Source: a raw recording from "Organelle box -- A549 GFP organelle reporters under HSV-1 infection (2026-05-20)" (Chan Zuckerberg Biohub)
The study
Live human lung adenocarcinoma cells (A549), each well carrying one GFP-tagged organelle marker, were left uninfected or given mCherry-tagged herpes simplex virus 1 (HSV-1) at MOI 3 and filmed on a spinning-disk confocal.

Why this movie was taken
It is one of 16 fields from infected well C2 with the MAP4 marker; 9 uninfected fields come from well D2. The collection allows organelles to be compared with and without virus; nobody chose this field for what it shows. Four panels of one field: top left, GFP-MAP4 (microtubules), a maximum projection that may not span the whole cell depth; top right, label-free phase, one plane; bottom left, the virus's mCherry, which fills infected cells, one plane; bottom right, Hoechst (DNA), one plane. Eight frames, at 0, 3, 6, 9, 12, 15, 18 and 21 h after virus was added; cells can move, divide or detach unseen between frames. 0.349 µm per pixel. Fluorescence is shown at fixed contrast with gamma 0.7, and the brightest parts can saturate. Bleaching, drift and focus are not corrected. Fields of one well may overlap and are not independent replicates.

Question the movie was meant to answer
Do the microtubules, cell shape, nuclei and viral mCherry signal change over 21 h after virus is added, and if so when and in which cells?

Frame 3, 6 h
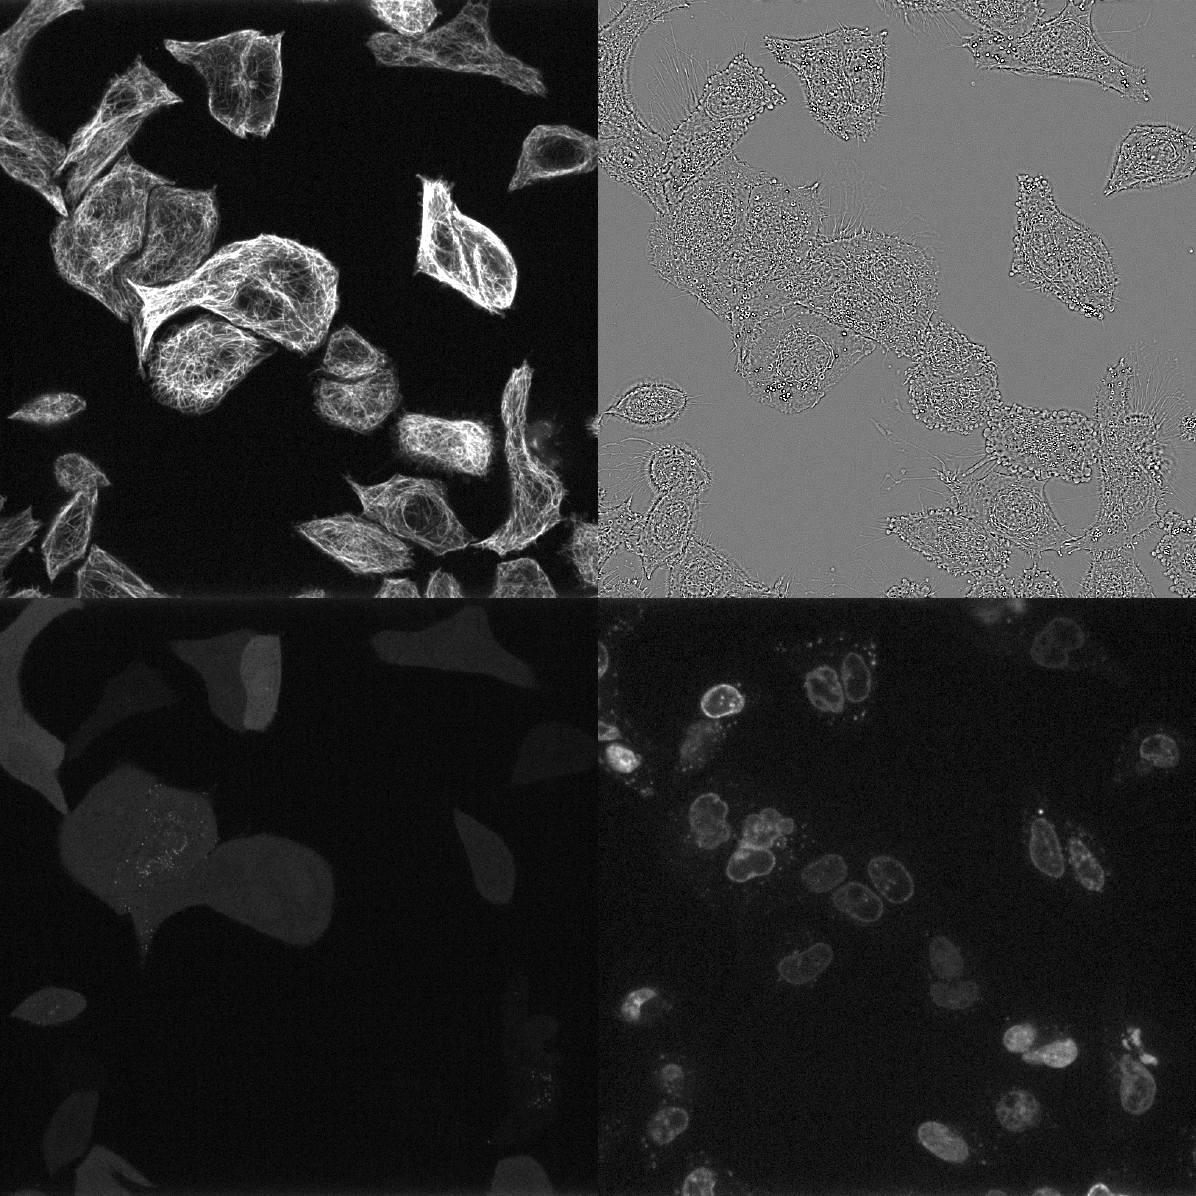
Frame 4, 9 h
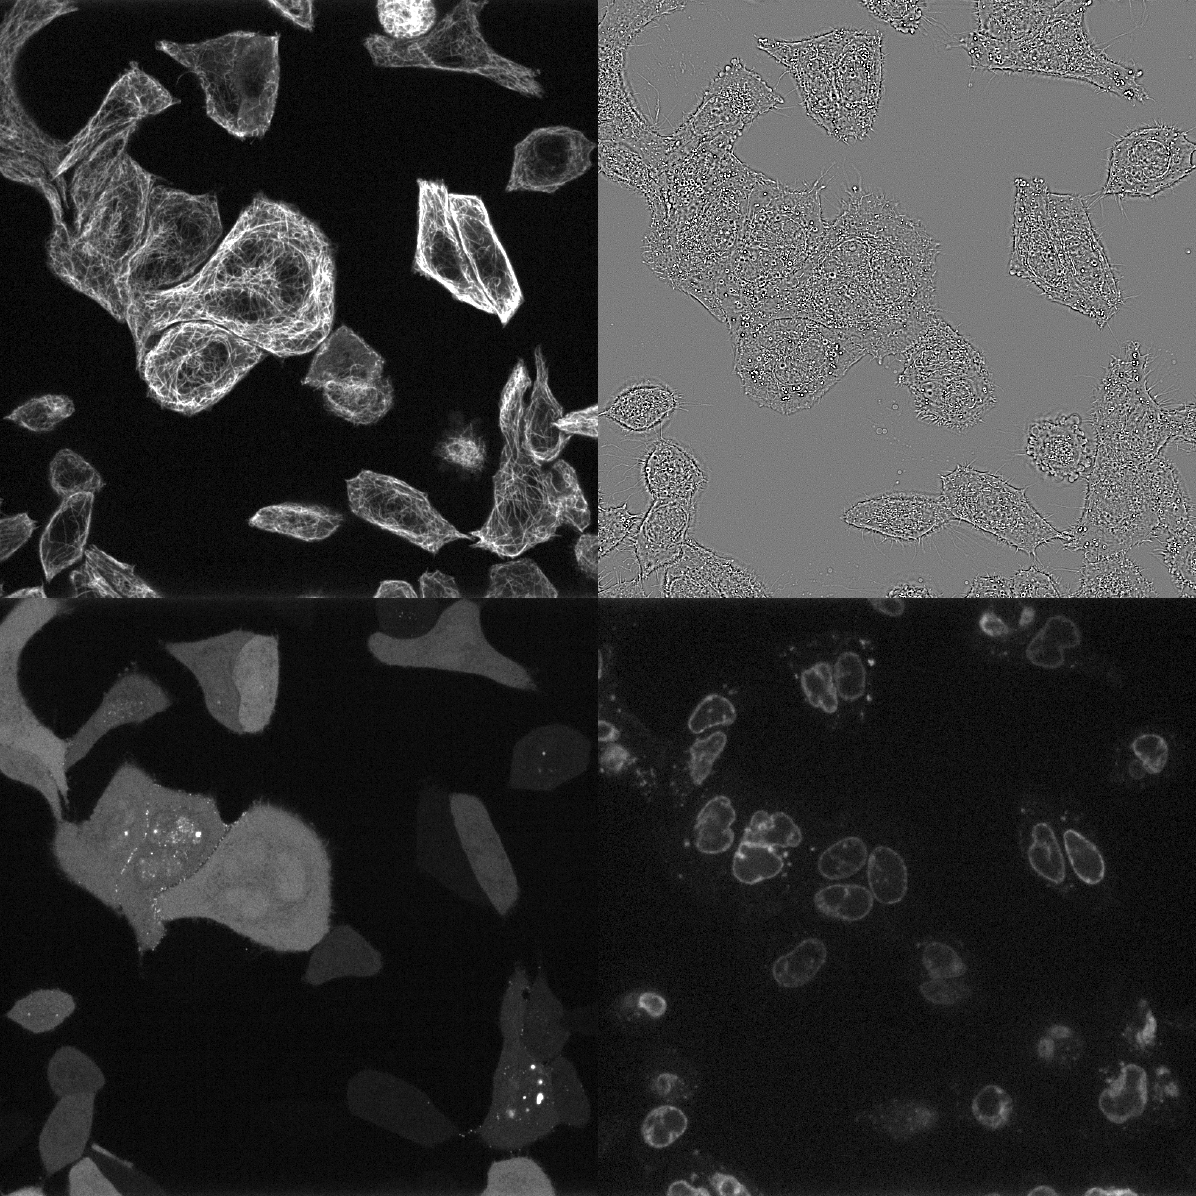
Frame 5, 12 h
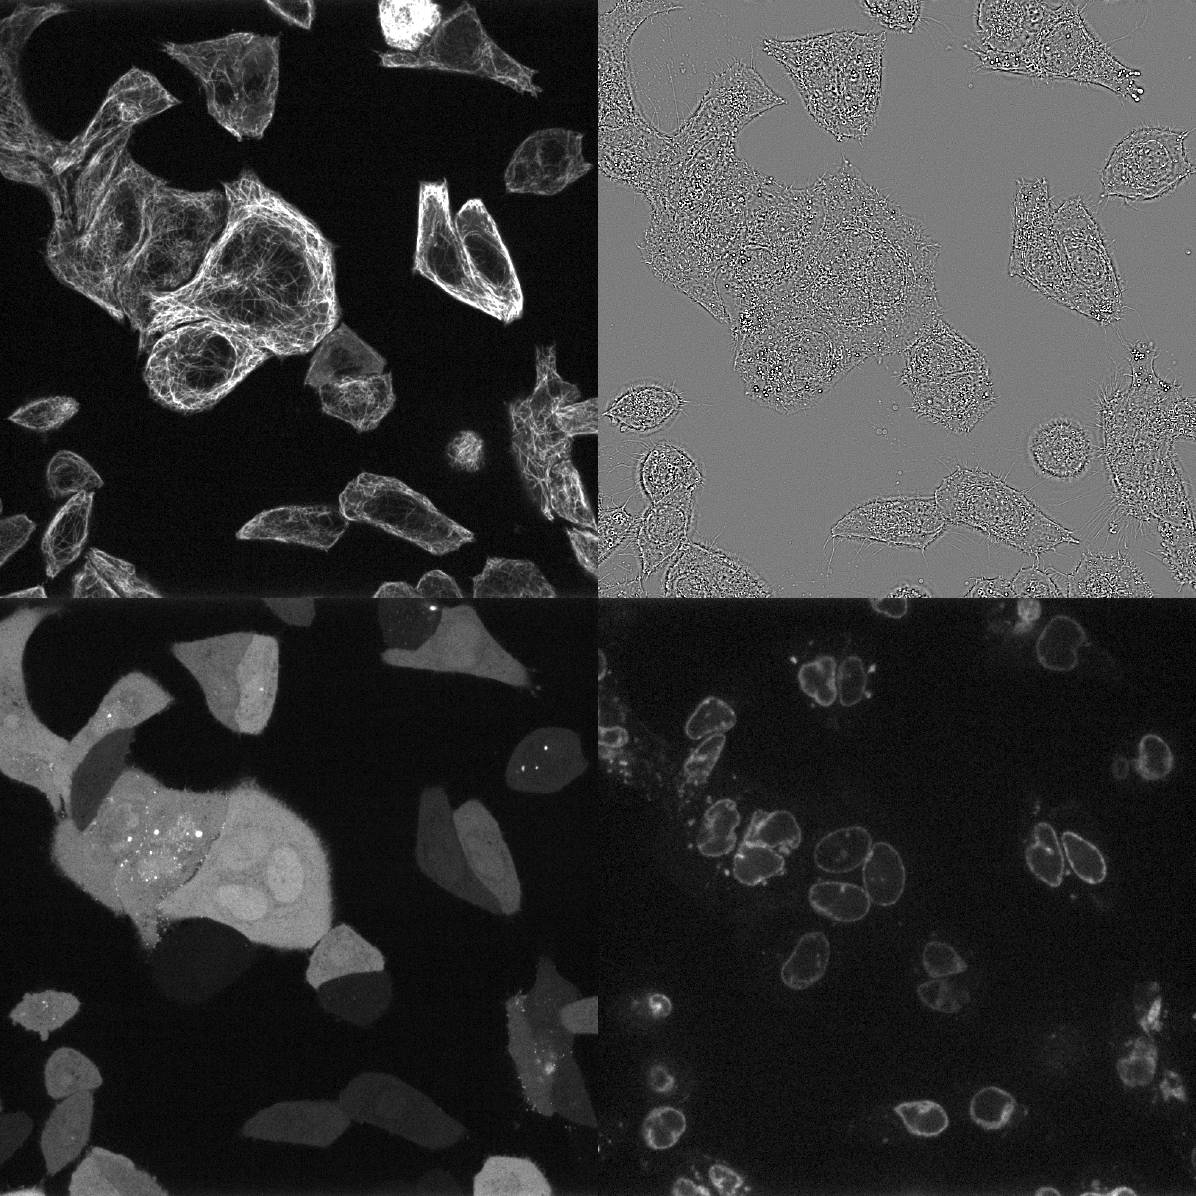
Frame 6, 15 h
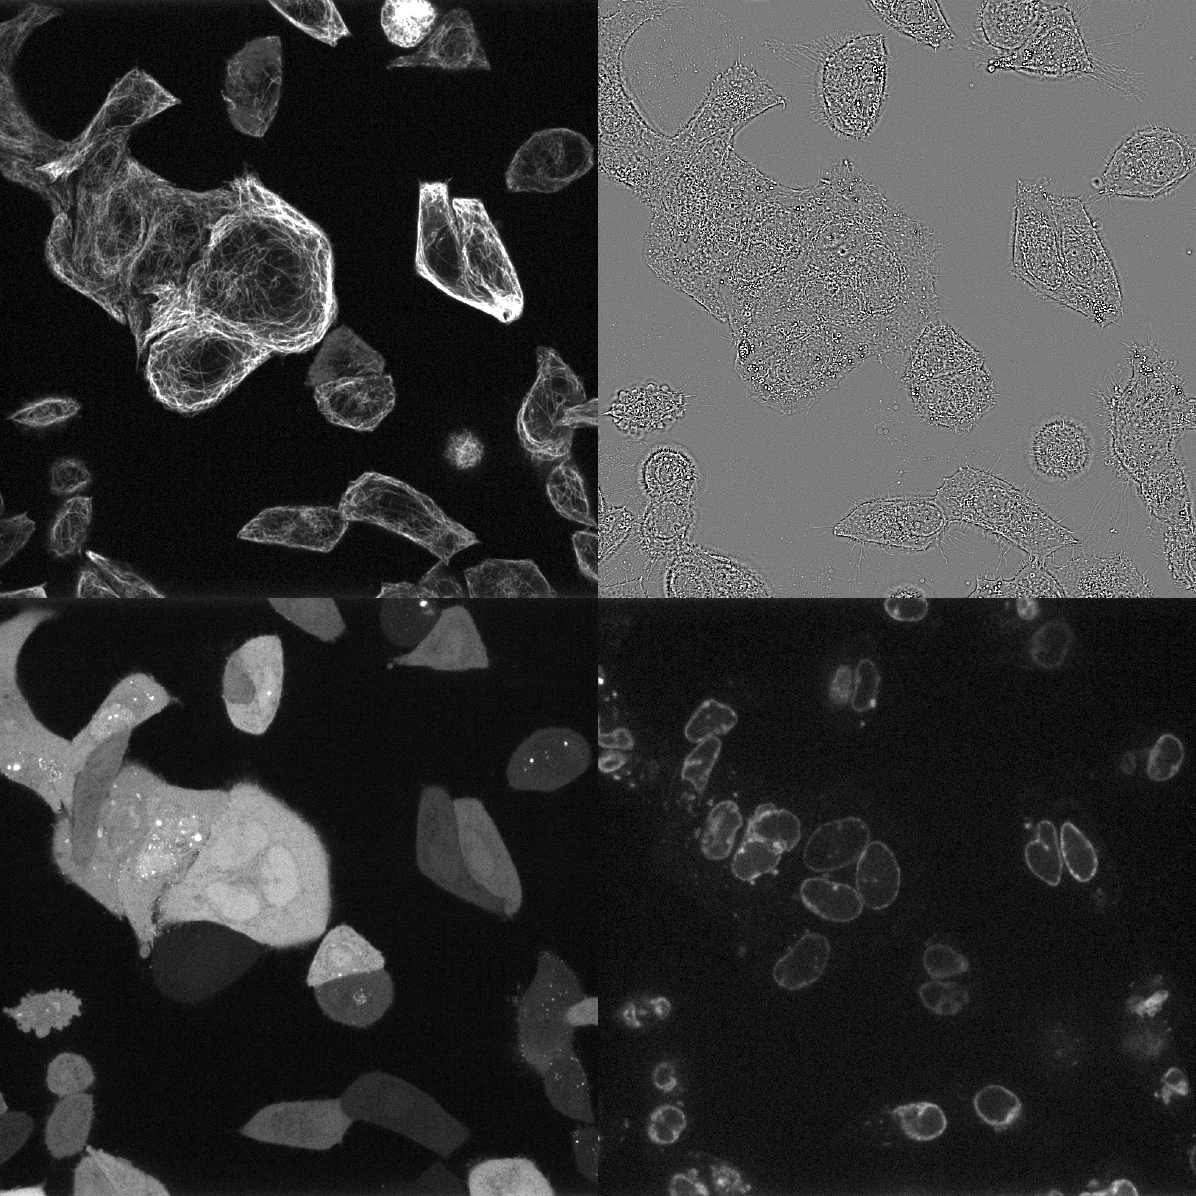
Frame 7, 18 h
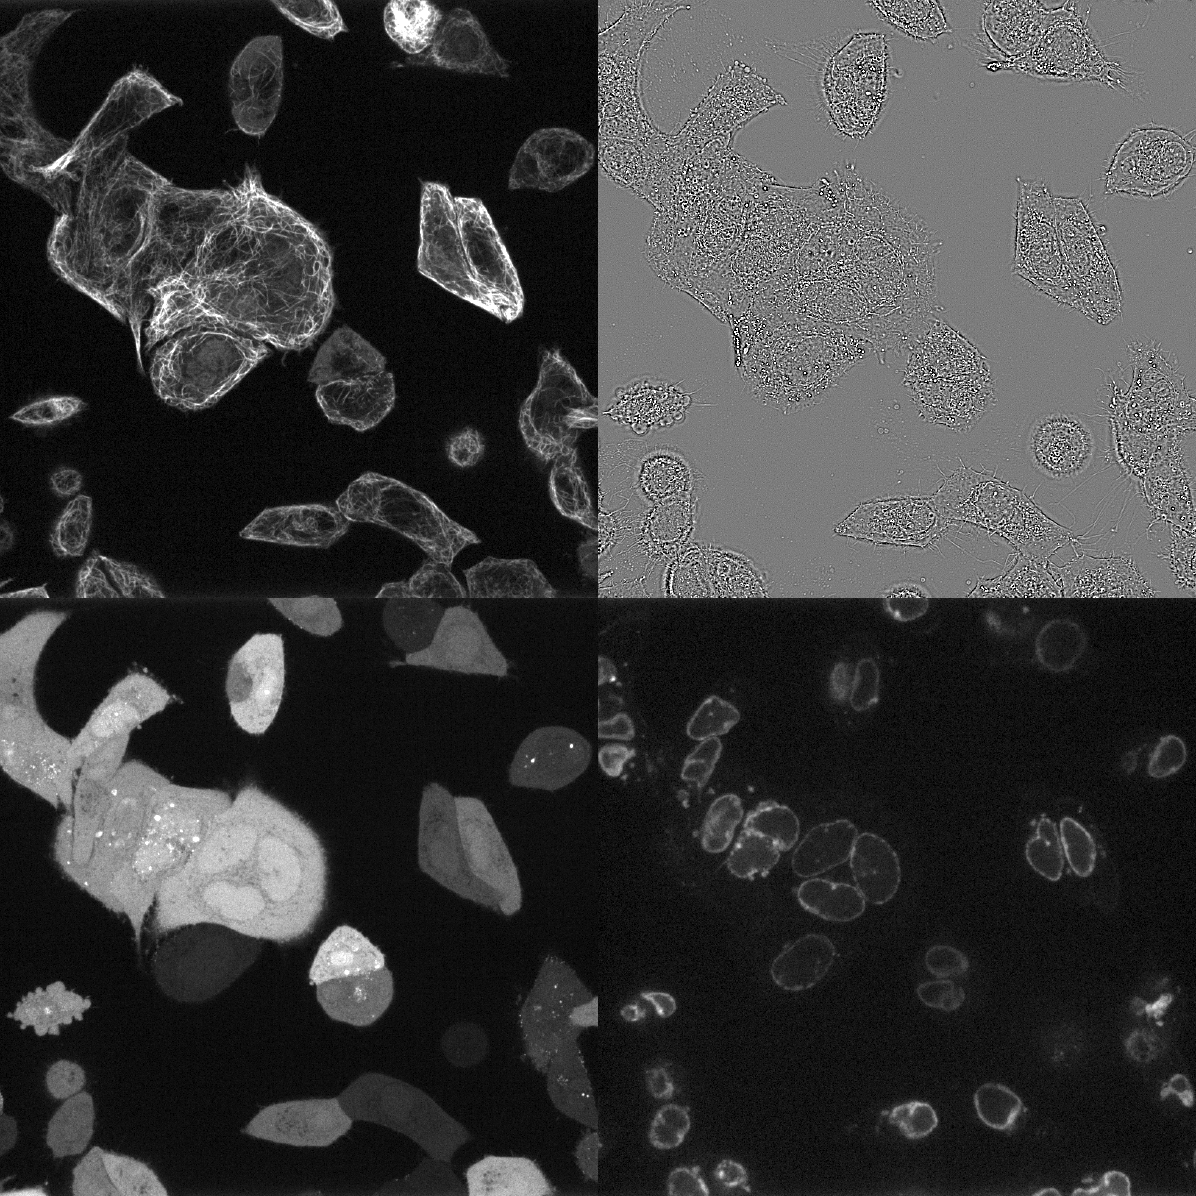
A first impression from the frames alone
Nucleus remodels fully and swells in a cell with almost no viral reporter. Seen: this cell stays barely mCherry-positive to 21 h, while neighbours become very bright. Its Hoechst nevertheless moves to the nuclear rim, then breaks into beads around a nucleus about twice its 0 h area, and MAP4 rearranges into a ring around it. Its endpoint resembles that of the very bright trinucleate cell. Established: HSV-1 replication compartments can displace and marginate chromatin. Inference: genome replication may proceed while reporter expression stays low, for example through reporter loss or silencing, a mutant genome or host shutoff. A contact-borne stress from the infected neighbour is another possibility. If common, this would mean that sorting cells by mCherry misclassifies some infected ones.

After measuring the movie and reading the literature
Dim-reporter cell remodels its nucleus just as fully
One herpes-infected cell whose red viral marker came on late and stayed about ten times dimmer than its neighbour's still doubled its nuclear area and pushed its DNA to the edge, and two other dim cells of nine found also showed a clear DNA rim, though none of those was shown to double.

What cannot be tested comes first: no viral DNA or replication protein was imaged and no drug was used, so that the virus replicates in this cell is an inference from known biology.

Seen: the cell below the island does what the first reader described. Its slightly bilobed nucleus doubles in area over 21 h, Hoechst moves to a rim that ends beaded, and MAP4 opens into a ring. Rim values at 12-15 h (2.2-2.4) match the far brighter trinucleate neighbour (2.1-2.6). The nucleus stays in focus from 12 h, but it is a single plane, and the MAP4 ring is from a projection.

One part of the wording is wrong. The cell is not nearly free of reporter: mCherry appears at about 9-12 h and levels off at roughly a tenth of the neighbour, with the cell's own sharp outline. Uninfected nuclei never exceeded 4.8 on this scale. It is an infected, late- and low-expressing cell; contact stress is not needed.

Is this a pattern? Modestly. Rims are nearly absent from uninfected wells (1 of 680 measurements) and in infected wells become commoner with reporter only up to about 50-100, then flatten near 62%. At 15-21 h rim and reporter are uncorrelated, also after dropping blurred nuclei. Of nine dim cells found by eye in four infected fields, three have a measured rim: this cell, one below right in the same field, and one in field_C_2_8 with almost the same reporter curve. Three more look rimmed but score low, two have none and one is unreadable.

Against this reading: the automatic list gives only 2 of 6 dim nuclei with a rim, both from this field, though the others are blurred or merged. Nuclear doubling with dim reporter is shown once. Uninfected nuclei also grew up to twofold in unchecked automatic tracks. A rim ahead of visible reporter occurred in 2 of 49 tracks, and the field_C_2_8 cell does not show it. The focal cell is the extreme of 85 rimmed measurements.

Untested: why the reporter is low. Few genomes, late entry, a weak or damaged reporter and shutoff all fit.

The nearest paper opened, PMC6832731, already shows margination and swelling by HSV-1; PMC6570482 and PMC10901367 show the variable onset and load. What remains is a low-reporter example of a known change, useful as a caution that a high mCherry gate would miss it, while a gate just above background catches it from 12 h. All infected fields share one well and are not independent replicates.

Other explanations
1. Defective, recombinant or silenced reporter with normal replication (about 8%): fits a plateau of 70 after full remodelling. Against: the reporter is expressed and dim values form a continuous tail. Not testable.
2. Contact stress or mCherry transfer from the neighbour without infection (about 2%): against, sharp-edged own signal and a similar dim rimmed cell in field_C_2_8 whose MAP4 and mCherry views show no bright cell wrapped round it.
3. Plane artefact (about 2%): an even mCherry fill and a sharp Hoechst rim are seen together at 12-21 h; only a z-stack would exclude a height effect on area.
4. Growth or phototoxicity (about 3%): no rims in uninfected wells, but automatic tracks of 21 uninfected nuclei gave last/first area 0.78-2.06 (links not hand checked), so doubled area alone is not viral.
Order of events: rim before visible reporter is weak. Only 2 of 49 tracks crossed rim 1.4 at interpolated mCherry <5 (this cell and one in field_C_2_4 that later turned bright), sampling is 3 h, and in the field_C_2_8 cell the rim came with the reporter (0.9 at 9 h, 1.4 at 12 h with mCherry 14).

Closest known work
Nearest: PMC6832731 (passages opened): growing HSV-1 replication compartments displace Hoechst-stained chromatin to the rim and nuclei swell. Same change; chosen cells were reporter-positive and the passages do not plot rim against reporter. Left as new: only that a full change can occur in a cell with about a tenth of its neighbour's reporter (1 cell; rim without shown doubling in 2 more).
PMC6570482 (passages opened): HSV-1 onset and viral load vary greatly among cells, late onsets at 8 and 11 h read as secondary infection. No rim measure in passages read.
PMC10901367 (passages opened): early and late reporter onsets weakly linked in single cells (R2 0.23).
PMC12153267 (passages opened): progeny needs late protein above a threshold, so a dim cell may yield little.
PMC7948757 (passages opened): microtubules clear from and bundle round the juxtanuclear region.
PMC10374626 (passages opened): viral transcripts vary with cell state; signalling changes in uninfected neighbours.
PMC5378911, PMC8673650, PMC2882321: abstracts only.

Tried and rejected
GFP bleed-through into mCherry: rejected. Neighbour glare: rejected; background outside the cell rises only 11 to 16 while the cell has its own outline. MAP4 comparison with uninfected wells: dropped, GFP in field_D_2_5 is far dimmer. Doubling as a virus-specific sign alone: rejected. My earlier '0 of 3 other movies' for dim cells with rim: wrong, because segmentation had missed the field_C_2_8 cell; doubling remains 0 of 3. Its area, about 276 to 362 µm² at one threshold, is uncertain because the nucleus is bilobed and touched the edge. Rim metric fails on lobed or small nuclei. Trinucleate cell as area comparator: nuclei merge or drop out at 9, 18 and 21 h.

